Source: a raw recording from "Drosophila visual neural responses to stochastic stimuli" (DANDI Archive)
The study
The authors image neurons of the motion-detection circuit in the optic lobe of living fruit flies viewing visual stimuli. They alter ion channel expression in single cell types to ask how the timing of inputs to the direction-selective T4 and T5 cells sets the speed tuning of motion detection.

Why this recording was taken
It is one of many made to measure the visual responses of individual cell types in control and manipulated flies. This female fly has RNAi against a nicotinic acetylcholine receptor in Mi1, a medulla neuron that excites T4. Mi1 neurons carry GCaMP6f (brighter when calcium rises), imaged by two-photon at 930 nm. One grey panel shows fluorescence at fixed contrast; scale and orientation are not recorded. The clip covers 0 to 59.69 s in 195 frames, each averaging 4 raw frames (about 0.31 s, assuming the stated 13 Hz), so faster changes are blurred. It is an excerpt (raw frames 725-1504 of 11577), not chosen for its content. What was shown to the fly during the clip is not stored. Stripes or uniform flicker are probably stray stimulus light; black margins and jumps can come from motion correction. Bleaching is not corrected.

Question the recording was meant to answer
Does Mi1 fluorescence change over time during a visual-stimulus session in this fly, and if so where and how fast?

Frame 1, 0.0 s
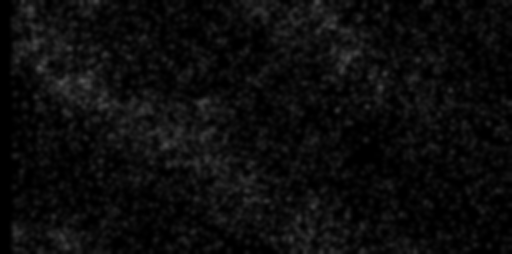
Mi1 neurons repeat once per column across the fly's medulla, so each one samples a single point in visual space. In other work, Mi1 dendrites arborise in layers M1 and M5 and its output terminals in M9-10. Light increments depolarise Mi1: L1 releases less glutamate, which lifts inhibition through the chloride channel GluCl-alpha, while L3 and L5 add cholinergic drive (PMC7655108). The sign inversion is not the work of one receptor alone: deleting GluCl-alpha from specific ON cells leaves their responses, because GABAergic inhibition through Rdl also contributes (PMC6845231). Mi1 then releases acetylcholine onto T4 dendrites in M10, supplying an excitatory input to ON motion detection. Here RNAi targets one nicotinic receptor subunit or gene in Mi1 itself, so the experiment asks how Mi1 responds when part of its cholinergic input is probably weakened. GCaMP6f reports the calcium that follows depolarisation.

At this moment Mi1 calcium looks low. GCaMP6f is only slightly above the noise, in a broad oblique band of neuropil, a fainter parallel band and a patch at the edge. These are probably layers where the arbors of many Mi1 cells lie side by side, though without scale or orientation I cannot name them. The close-up shows weak, patchy signal and no clearly active column. Low calcium, sparse indicator expression or low laser power could each explain the dimness, so one frame cannot show whether the knockdown has silenced these cells.

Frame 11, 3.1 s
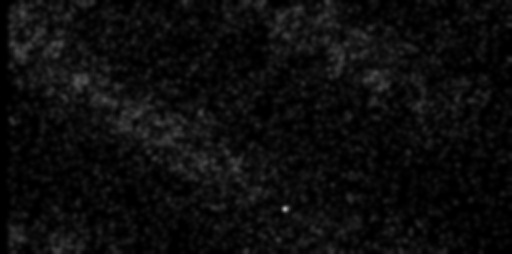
Mi1 calcium stays near its starting level over these three seconds, with no rise or fall that stands out from the frame-to-frame noise. The two parallel bands and the edge patch keep their arrangement, which supports reading them as fixed layers of Mi1 arbors. A slightly brighter clump in the main band recurs near the same place, probably where arbors or indicator are denser.

A strong response shared by many columns should lift the arbors together along a layer, and GCaMP6f's decay over hundreds of milliseconds would probably carry it into the next frame. No such wave appears. Neighbouring columns could still be responding weakly and out of step, as they would if each saw a different, rapidly changing point of light, and averaging would blur this. The sharp point beyond the band at 3.1 s appears in one frame only, so it is more likely detector noise than a Mi1 terminal firing. This quiet does not yet implicate the receptor knockdown, because the stimulus is unknown.

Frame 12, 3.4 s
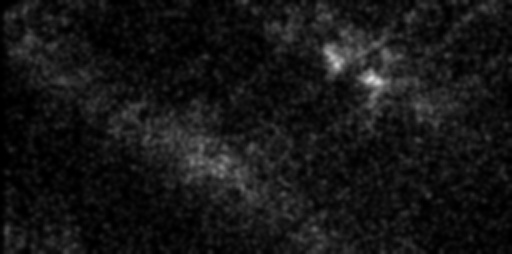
Mi1 calcium has probably risen sharply in a few columns. Two neighbouring patches of the fainter layer, barely above noise at 3.1 s, grow about fourfold brighter one frame later, and the middle stretch of the main band roughly in line with them more than doubles. A thin neurite beside the patches runs along the line joining these two places, as expected if the same Mi1 cells carry depolarisation between arbors in different layers. A rise within about 0.3 s fits GCaMP6f following depolarisation, probably an ON response where light increased in those columns' part of visual space.

The main band's opposite flank does not rise at all, while its other, far end doubles only weakly, so this is not uniform stray light. The image margin also shifted, however, so tissue movement could have brought brighter arbors into focus. The flank's steady brightness argues against a large focus change, and a decay in place would add to that. If this is a response, the knockdown has not silenced these Mi1 cells.

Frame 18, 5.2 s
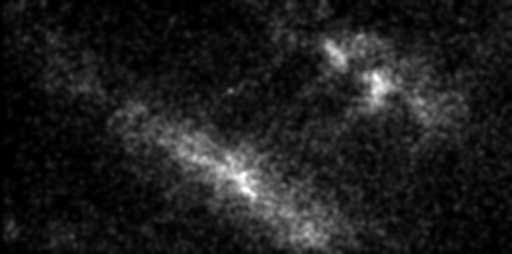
Mi1 calcium has probably kept climbing and spread across columns, so the rise at 3.4 s looks like the start of a longer response. The main arbor layer brightens first in its middle stretch at about 3.7-4.0 s, then in the stretches on either side by 4.6-4.9 s. The fainter layer's two patches keep rising to about 4.6-4.9 s, and arbors beyond them join in late. A thin neurite running from one patch toward the main layer's bright stretch supports the idea that the same Mi1 cells link both layers.

GCaMP6f can rise within about 0.1 s, so this buildup over more than a second suggests sustained drive or successive recruitment of columns, perhaps by light spreading across visual space, rather than one brief flash. By 5.2 s the brightest arbors have eased, but the layer remains well above its 3.4 s level.

The tissue jumps sideways far enough at 4.6-5.2 s for motion correction to lose a strip of the field, so some movement is certain. But the main layer's opposite flank holds its brightness through 4.9 s while other arbors gain up to tenfold, so a focus shift alone is a poor explanation. If calcium is the cause, Mi1 still responds despite the knockdown.

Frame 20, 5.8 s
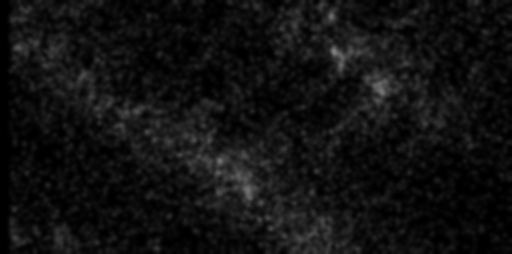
Mi1 calcium probably falls quickly across both layers here, ending the response that built from 3.4 s. The two layers decline nearly together, most arbors reaching half of their peak between 5.4 and 5.6 s; the fainter layer's two patches, and the neurite leading from one of them, still stand out at 5.5 s but have faded by 5.8 s. A loss over about 0.6 s fits calcium clearance plus GCaMP6f's own decay once drive stops. One likely cause is a light decrement: L1 would release more glutamate, restoring chloride-mediated inhibition of Mi1, while cholinergic excitation wanes.

Dim remnants of the patches and of the main layer's brightest stretch keep nearly the same positions, so the arbors have not simply left the plane. The opposite flank neither brightened with the response nor dims with its end, so that part of the layer has stayed in focus. Together these weaken the focus-drift explanation, although the margin shifts at 5.8 s and some movement remains. Without the stimulus record or a control fly, the decay cannot be tied to the receptor knockdown.

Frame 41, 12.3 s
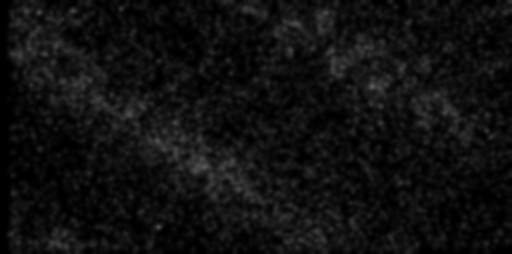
Mi1 calcium probably finishes its fall by about 6.8 s and then stays at its earlier resting level for about four seconds, with no second response as large as the one from 3.4 to 5.2 s. The main layer's opposite flank keeps the same brightness throughout, so the quiet is not a general loss of signal or focus. A patchy brightening in one stretch of the main layer at 9.2 s lasts a single frame and is no larger than the noise.

From about 11 s the signal creeps up. Arbors farther along the fainter layer lead, reaching about twice their resting level by 12.0 s, and by 12.3 s the two familiar patches and the main layer's middle stretch have begun to follow. Mi1 cells are perhaps receiving a weak new light increment, earliest in the columns beyond the patches.

The motion-correction margin widens during the quiet and narrows as the signal returns, so tissue movement may add to the change. It would have to favour a few arbors while leaving the flank untouched.

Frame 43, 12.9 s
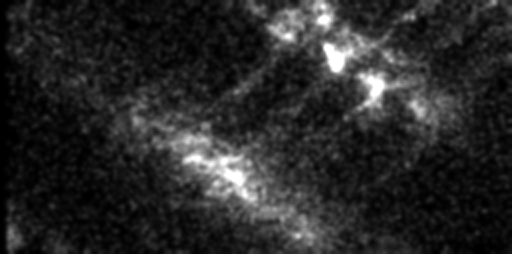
Mi1 calcium probably surges again, strongly enough for the fainter layer's patches to outshine most of the main layer. Both layers rise together at 12.6 s and roughly double again by 12.9 s. The signal is then concentrated in a few branched arbors of the fainter layer and the middle stretch of the main one. Several thin, roughly parallel neurites now cross between the layers, and another leaves the fainter layer on its far side, as expected of Mi1 axons linking arbors along their columns.

This growth over two frames fits an ON response, with remaining receptors or disinhibition downstream of L1 still able to drive these cells despite the knockdown. A separate structure at the very edge of the field also begins to brighten, while the patch beside it does not. The main layer's opposite flank stays at its resting brightness, either because its columns saw no light increment or because those processes do not respond.

The patches brighten almost in place, and the flank neither sharpens nor blurs, so calcium is a better explanation than a tilt in focus, though small sideways movement continues.

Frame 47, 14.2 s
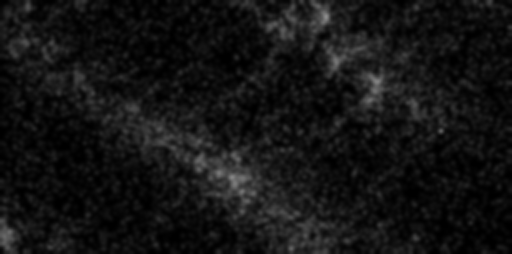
Mi1 calcium probably holds its peak until about 13.2 s and then falls, ending this second surge. At 13.2 s both arbor layers are still strong, and the thin neurites crossing between them and leaving the fainter layer's far side are easy to follow. By 13.5 s the main layer has narrowed to its brightest middle stretch while the fainter layer's patches stay bright. Both layers then drop steeply at 13.8 s, and by 14.2 s only about a fifth to a third of the rise remains. Loss of drive, followed by calcium clearance and GCaMP6f's own decay, would fit this speed.

The surge lasts just over a second, shorter than the first, so these Mi1 cells can probably respond repeatedly despite the knockdown.

The patches dim in place and the opposite flank keeps its resting brightness, both of which favour calcium over a focus change. The structure at the edge behaves differently: it rises later than the arbors, is still near its maximum at 13.8 s and remains clear at 14.2 s. It may be an Mi1 process of cells driven slightly later or releasing calcium more slowly.

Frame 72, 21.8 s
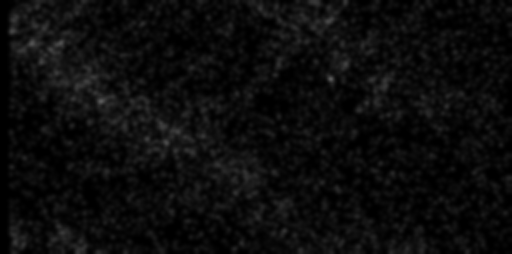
Mi1 calcium probably finishes falling between 14.2 and 15.4 s and then stays low for more than six seconds, with no new surge. The main layer's middle stretch and the fainter layer's patches settle at almost the same level they had in the first three seconds, so they have returned to rest rather than disappeared. Small flickers since then are no larger than noise. A long low phase fits Mi1 cells receiving no light increment, or being held down by inhibition if their columns went dark.

The main layer's opposite flank now looks the clearest part of the tissue only because everything else has dimmed; its own brightness has hardly changed since the start. That steady reference, with the same faint arbors still in their places, makes it unlikely that the silence comes from the focal plane moving onto different arbors. The motion-correction margin has reopened, so the tissue has shifted a little within the plane. The edge structure fades last, still clear at 14.8 s and near rest by about 15.7 s. The receptor knockdown cannot be judged from this silence, because the stimulus is unknown.

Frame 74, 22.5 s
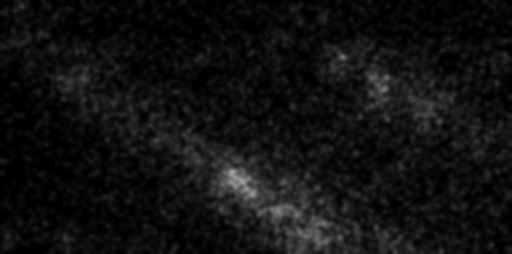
The quiet phase ends as Mi1 calcium probably rises again, while the tissue also moves. The main arbor layer's middle stretch doubles at 22.2 s and more than doubles again by 22.5 s, together with the stretch beyond it at the far end. The fainter layer lags by about a frame: its patches are unchanged at 22.2 s, and at 22.5 s the one nearer the far end returns with a neighbouring cluster, more strongly than its partner. A rise this fast in arbors seen in both earlier surges would fit a third ON response, carried by the same Mi1 cells between layers.

At 22.5 s the opposite flank and the edge patch look dimmer, but a large sideways jump has cost motion correction part of the upper and outer margins of the field, where these structures lie. Their loss therefore need not mean a change in calcium or focus, and the same lost strip hides some of the fainter layer. The long silence still looks like low calcium, because the arbors had returned to their earlier resting level. This cannot show how the knockdown affects Mi1.

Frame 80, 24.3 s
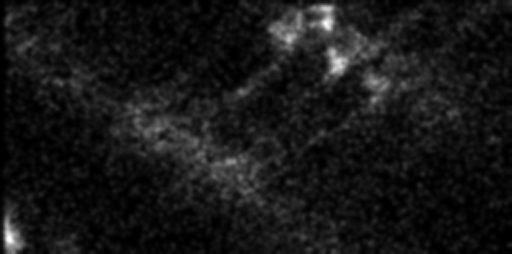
A wave of Mi1 calcium probably crosses neighbouring columns, making this the clearest of the three surges. In the fainter layer, the arbor nearer the far end, with another beyond it, leads at 22.8 s. The forked arbor follows by 23.1-23.4 s, and two more arbors on the fork's other side are bright by 23.7 s. The main layer's activity moves the same way, from its far end through the middle stretch to the opposite side, about a third of a second per stretch and roughly a second overall. The thin neurites joining the layers light up in matching order, so the same Mi1 cells are probably recruited column by column. A light edge or bar sweeping across visual space would do this, since Mi1 columns map it point by point.

The far stretches dim first and the later-recruited arbors outlast them, with both layers falling by 24.3 s. This decay occurs in place with the margin nearly closed, which favours calcium. The tissue did jump far sideways at 22.5-23.4 s, hiding the last two arbors until then, so their exact onset is uncertain, but the main layer's order lay within view throughout. The bright edge structure is prominent from 23.7 s and lags the arbors. Mi1 apparently still responds despite the knockdown.

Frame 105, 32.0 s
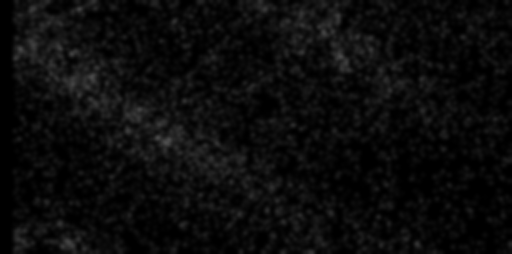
Mi1 calcium probably completes its fall by about 25.8 s and then stays low for more than six seconds. Both arbor layers are already near their quiet level by 24.9 s, with only faint remnants of the fainter layer's arbors at 25.5 s, too weak to show any order. The end of the wave itself was ordered: the columns reached first lost their signal first, as drive stopped and calcium and GCaMP6f decayed. Most of the loss comes before the motion-correction margin widens, which favours calcium over displacement, and the main layer's opposite flank stays at its usual brightness.

The edge structure also dims sharply by 25.5 s and is near its resting level by about 26.5 s, more slowly than the arbors. It therefore behaves like an active Mi1 process rather than tissue that merely moved into view.

Surges began near 3.4, 12.6 and 22.2 s, so a stimulus repeating every nine to ten seconds is a plausible guess. The fainter layer's slight clearing at 32.0 s is too close to noise to count as a fourth. The silence cannot be blamed on the knockdown.

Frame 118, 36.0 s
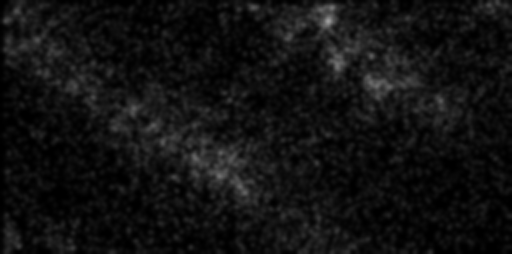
Mi1 calcium stays low until about 35.4 s and then probably rises again by 36.0 s, starting a fourth surge. In the fainter layer, an arbor on the outer side of the forked one moves first: it is about twice its resting level at 35.7 s and three times at 36.0 s, when the two familiar patches join. A broader arbor beyond the patches and a far one are also about twice their resting level, but they had crept up to that point since about 35 s. The main layer brightens mostly in the stretch that led earlier surges. The early lead of one side hints at an order across columns, with light perhaps reaching that side first. Depolarisation shared along the same Mi1 cells would raise both layers this quickly.

The main layer's opposite flank keeps its brightness. The margin closes further, but it had already narrowed by 34.8 s without comparable brightening, which favours calcium.

This onset comes nearly 14 s after the last, so my guess of a nine-to-ten-second repeat now looks wrong; stimuli or movement may be irregular. If calcium is the cause, these Mi1 cells remain excitable despite the knockdown.

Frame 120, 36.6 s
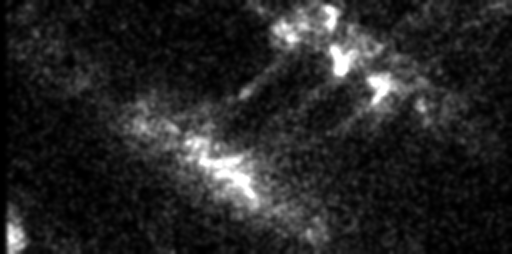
Mi1 calcium probably climbs steeply across both layers, confirming the fourth surge that was only starting at 36.0 s. In the fainter layer, the forked arbor dominates at 36.3 s, already near its full brightness, with its neighbour and the outer arbor that moved first at little more than half of theirs. By 36.6 s all of these and a further outer arbor are strong, and a weaker one has appeared beyond the neighbour. The main layer's middle stretch rises in parallel, but its far end lags, still well below full brightness at 36.6 s. This order could be light increasing over many columns with different delays, or a fast sweep that reaches the far columns last. Neurites crossing between the layers become visible, as expected if depolarisation spreads along whole Mi1 cells.

The edge structure brightens strongly too, slightly after the arbors, so it may be another level of Mi1 arbors.

The main layer's opposite flank stays at its resting brightness and as sharp as before, so a focus tilt is an unlikely cause of this rise. The knockdown therefore probably leaves Mi1 able to respond strongly, but how much it has weakened cannot be judged without a control.

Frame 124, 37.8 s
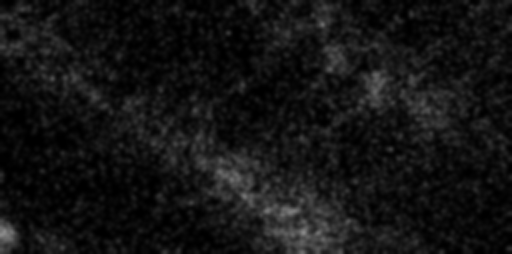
Mi1 calcium probably falls back within about a second, ending the fourth surge, and the fall is ordered across columns. In the fainter layer, the two outer arbors beyond the fork dim first, the forked arbor is much weaker by 37.2 s, and its neighbour lasts longest of these, still clear with its neurite at 37.5 s, while arbors beyond it peak only at 37.2-37.5 s. The main layer retreats the same way: the stretch nearest the opposite flank fades first, while the far end brightens by 36.9 s and outlasts the middle, a delay of about a quarter of a second per stretch. Shared order in both layers fits whole Mi1 cells losing drive column by column, as when a dark edge or the trailing edge of a bright bar passes. This order runs opposite to the third surge, which moved from the far end toward the outer arbors.

The familiar arbors fade nearly in place and the edge structure dims a little behind them, favouring calcium clearance and GCaMP6f decay. The opposite flank hardly changes, so a focus tilt is unlikely to have produced the order, though the tissue shifts slightly. How the knockdown shapes this decay remains unknown without a control.

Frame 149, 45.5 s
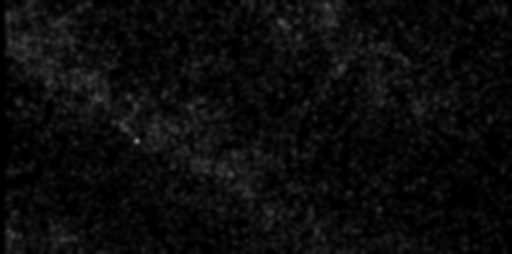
Mi1 calcium probably finishes its fall by about 39.1 s, stays low until about 42.2 s, and then rises and falls again in a fifth surge that begins near 42.5 s. By 42.8-43.1 s the forked arbor of the fainter layer leads, followed by the main layer's middle stretch. By 43.7-44.0 s its neighbour is much brighter, with its neurite running toward the main layer, and activity there extends to the far end. The order in both layers is therefore from the fork toward the far end, the reverse of the third surge, so a light edge may have crossed these columns in the opposite direction. By 45.5 s both layers are quiet, a loss that fits calcium clearance and GCaMP6f decay after drive stops.

This response is more confined than the others. The fork reaches only about a third of its fourth-surge brightness, and the two outer arbors and the main layer's stretch nearest the opposite flank barely respond. The edge structure hardly joins either, as if it goes with the outer columns. The opposite flank changes little, favouring local calcium. The margin closes with activity, so some movement accompanies it. Recurring surges suggest excitability survives the knockdown.

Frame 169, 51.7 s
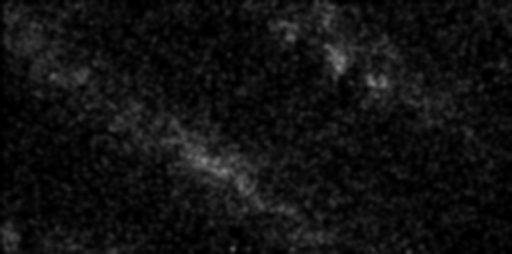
Mi1 calcium stays at rest for about five more seconds and then probably rises again, with a first hint at 51.4 s and a clear increase by 51.7 s that starts a sixth surge. The main layer's middle stretch becomes about three times brighter than at rest and its far end joins more weakly, while the fainter layer's two familiar patches return with weaker arbors beside them. Shared depolarisation along the same Mi1 cells, probably after a light increment, would raise both layers together; the order of columns is not resolved.

The same arbors dominate repeatedly, perhaps because their columns are driven most, or because they lie best in focus or hold more GCaMP6f. Onsets remain irregular, which fits a varying stimulus but also fly movement. The main layer's opposite flank keeps its resting brightness as these arbors rise, so a focus tilt is not needed to explain the onset. Mi1 probably remains excitable under the knockdown, with no sign here of progressive failure.

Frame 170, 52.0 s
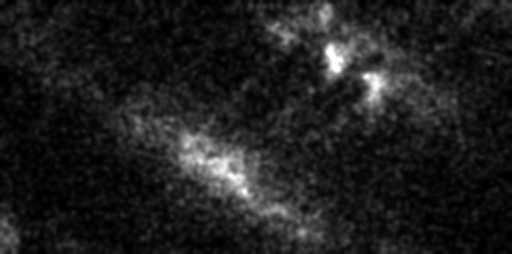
Mi1 calcium probably climbs steeply in both layers within one frame, so the sixth surge moves from onset to strong activity in about 0.3 s. In the fainter layer, the forked arbor and its neighbour brighten together, to about three times their level a frame earlier. The two outer arbors beyond the fork at least double as well but remain much weaker. The main layer intensifies along its middle stretch and toward its far end. Such a rise, strongest in a few columns, fits depolarisation shared along the same Mi1 cells after a light increment centred there. Unlike in the third and fifth surges, neither the fork nor its neighbour clearly leads, so a sweep is either absent or too fast to resolve.

The two main arbors brighten almost in place, favouring calcium, and the edge structure also rises modestly. The main layer's opposite flank softens slightly in this frame, so a small movement or focus change may add to the picture, but it is far too small to produce a threefold rise. Mi1 can probably still respond quickly despite the knockdown, but any weakening needs a control fly to judge.

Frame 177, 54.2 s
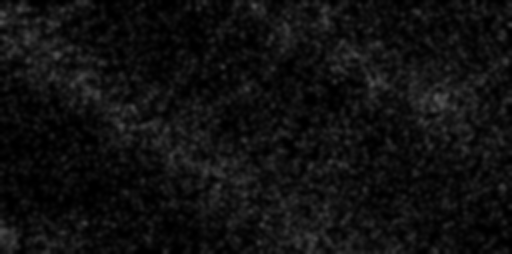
Mi1 calcium probably peaks near 52.3 s and then collapses in both layers, so the sixth surge lasts little more than a second. At the peak, the main layer's middle stretch and the fainter layer's two leading arbors are strongest, and neurites crossing between them become visible, as expected when depolarisation is shared along whole Mi1 cells. The arbor beyond the neighbour brightens modestly by 52.3-52.6 s, just after the first two, a slight hint of spread toward the far end as in the fifth surge.

Both layers are clearly weaker by 52.9 s and near their resting level by 53.5 s. The leading arbors fade together and nearly in place, which fits drive ending across these columns at once, followed by calcium clearance and GCaMP6f decay.

The opposite flank, slightly soft during the peak, becomes a little clearer as the middle stretch fades, so a small movement or focus change accompanied this surge; it is far smaller than the loss of signal in the arbors. By 54.2 s the arbors beyond the neighbour and the main layer's far end are about twice their resting level again, while the fork and its neighbour are quiet, so some columns may be receiving drive anew. The knockdown's effect on decay needs a control.

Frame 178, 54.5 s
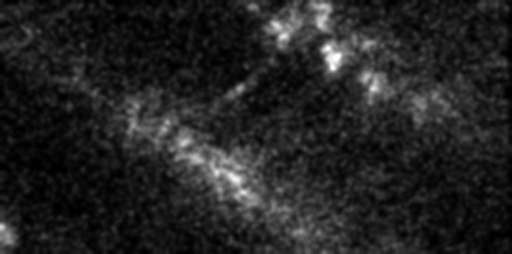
Mi1 calcium probably jumps again in both layers within one frame, starting a seventh surge only about three seconds after the sixth began. In the fainter layer, a row of arbors across several columns stands out together, the outer ones beyond the fork rising as steeply as the fork and its neighbour, with the far arbor changing least. The main layer's middle stretch rises from near noise, and a neurite between the layers becomes visible, as expected if whole Mi1 cells share depolarisation after light increases over several columns. A gain of about four- to sevenfold in 0.3 s, after so short a gap, suggests these cells recover quickly, with no sign of fatigue under the knockdown.

The main layer's opposite flank keeps its brightness and fine structure in the same step, so the tissue has not moved into a different focal plane, and there is no sign of surround inhibition there.

The edge structure brightens too, as in the fourth surge but hardly in the fifth. In each case it goes with the outer arbors beyond the fork, so it may belong to the same or neighbouring Mi1 columns.

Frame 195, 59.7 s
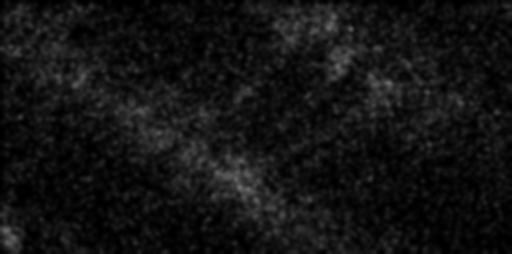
Mi1 calcium probably peaks near 54.8 s, stays close to that level for about another second, and then declines in steps, making this the slowest ending of the seven surges. At the peak, the fainter layer's arbors, the main layer's middle stretch and the neurites between them are all strong. The outer arbors and the neighbour lose half their signal by about 56.0 s, whereas the fork holds on until about 56.9 s; in the dim tail at 57.8 s the neighbour and its neurite are the clearer. This is not the clean one-way order of the fourth surge's ending. Both layers dip at 56.0 s and partly recover by 56.6 s, then fall to a low near 58.2 s and brighten weakly again at 59.4 s. The tail outlasts GCaMP6f's own decay, so drive probably fluctuates rather than simply stopping.

The edge structure rises and fades with the arbors, somewhat later, strengthening its link to Mi1 activity. The opposite flank stays close to its resting brightness, so a slow focus shift is unlikely to explain the decline.

Across the minute, irregular surges rise within about 0.3 to 2 s in largely the same arbors. Mi1 probably remains responsive under the knockdown; any weakening needs control flies and the stimulus record.

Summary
Mi1 cells repeat once per medulla column and relay local light increments to T4. Disinhibition downstream of L1 and cholinergic input depolarise them, and GCaMP6f reports the resulting calcium. Here two arbor layers, joined by thin neurites, stayed dim at first, then showed seven irregular surges. They began near 3.4, 12.6, 22.2, 36.0, 42.5, 51.7 and 54.5 s, with dim intervals of up to about ten seconds. Most built over 0.3 to 2 s and then fell within one to two seconds. The last peaked near 54.8 s and declined in steps, leaving some signal at 59.7 s. The third surge crossed neighbouring columns in order between about 22.5 and 24.0 s, as a passing light edge might cause; the fifth surge's rise and the fourth's fall ran the opposite way. Shared timing in both layers fits depolarisation of whole Mi1 cells. These are probably calcium responses that survive the knockdown. The leading arbors became nearly ten times brighter in place, while the main layer's opposite flank kept almost the same brightness and sharpness, which a change of focus would not do. Small tissue movements did accompany the surges.

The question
Yes for the change, only partly for its cause. Mi1 fluorescence changes strongly: the fainter layer's arbors, the main layer's middle stretch and far end, and the connecting neurites brighten and dim repeatedly, while the opposite flank does not. Compare the dim frames at 0.0, 11.1 and 45.5 s with 12.9, 22.8-24.3, 36.6, 52.3 and 54.8 s. The fastest rises occur within one frame, about 0.3 s (51.7-52.0 and 54.2-54.5 s), so their true speed may be hidden by averaging, and the brightest arbors saturate the display, so peaks are underestimated. The same arbors return to nearly the same resting level between surges, with little sign of run-down. Clips from two control flies and two other flies with this knockdown show smaller relative swings, but with unknown stimuli and different resting brightness this cannot show what drove the surges or whether the knockdown weakened or slowed them.

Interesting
1. Neighbouring Mi1 arbors brighten in sequence in opposite directions: from the far end in the third surge, at about a third of a second per stretch of the main layer, and toward the far end in the fifth; the fourth fades toward the far end. This could be light edges crossing columns in opposite directions. Fairly sure of the orders in the third and fourth, moderately of the fifth, unsure of the cause. Map each arbor's receptive field, then show edges moving both ways.

2. The opposite flank never joins the surges, and its steadiness is the best evidence against focus change. Its columns may look at a part of the scene without light increments, or its signal may be non-responsive processes or autofluorescence. Moderately confident that it is steady, unsure why. The tissue still shifts slightly with most surges, although similar positions also occur in dim frames, so the fly's behaviour could accompany or raise Mi1 activity. Record behaviour, and image with a calcium-insensitive red marker and flashes over the whole visual field.

3. The edge structure brightens strongly in the second, third, fourth and seventh surges and only weakly in the first, fifth and sixth. The outer arbors beyond the fork show the same pattern, and the edge structure tends to fall later than the arbors. It may be a further arbor level or another process of the same or neighbouring Mi1 columns. Low to moderate confidence. Label single Mi1 cells, trace the structure in a stack and test its receptive field.

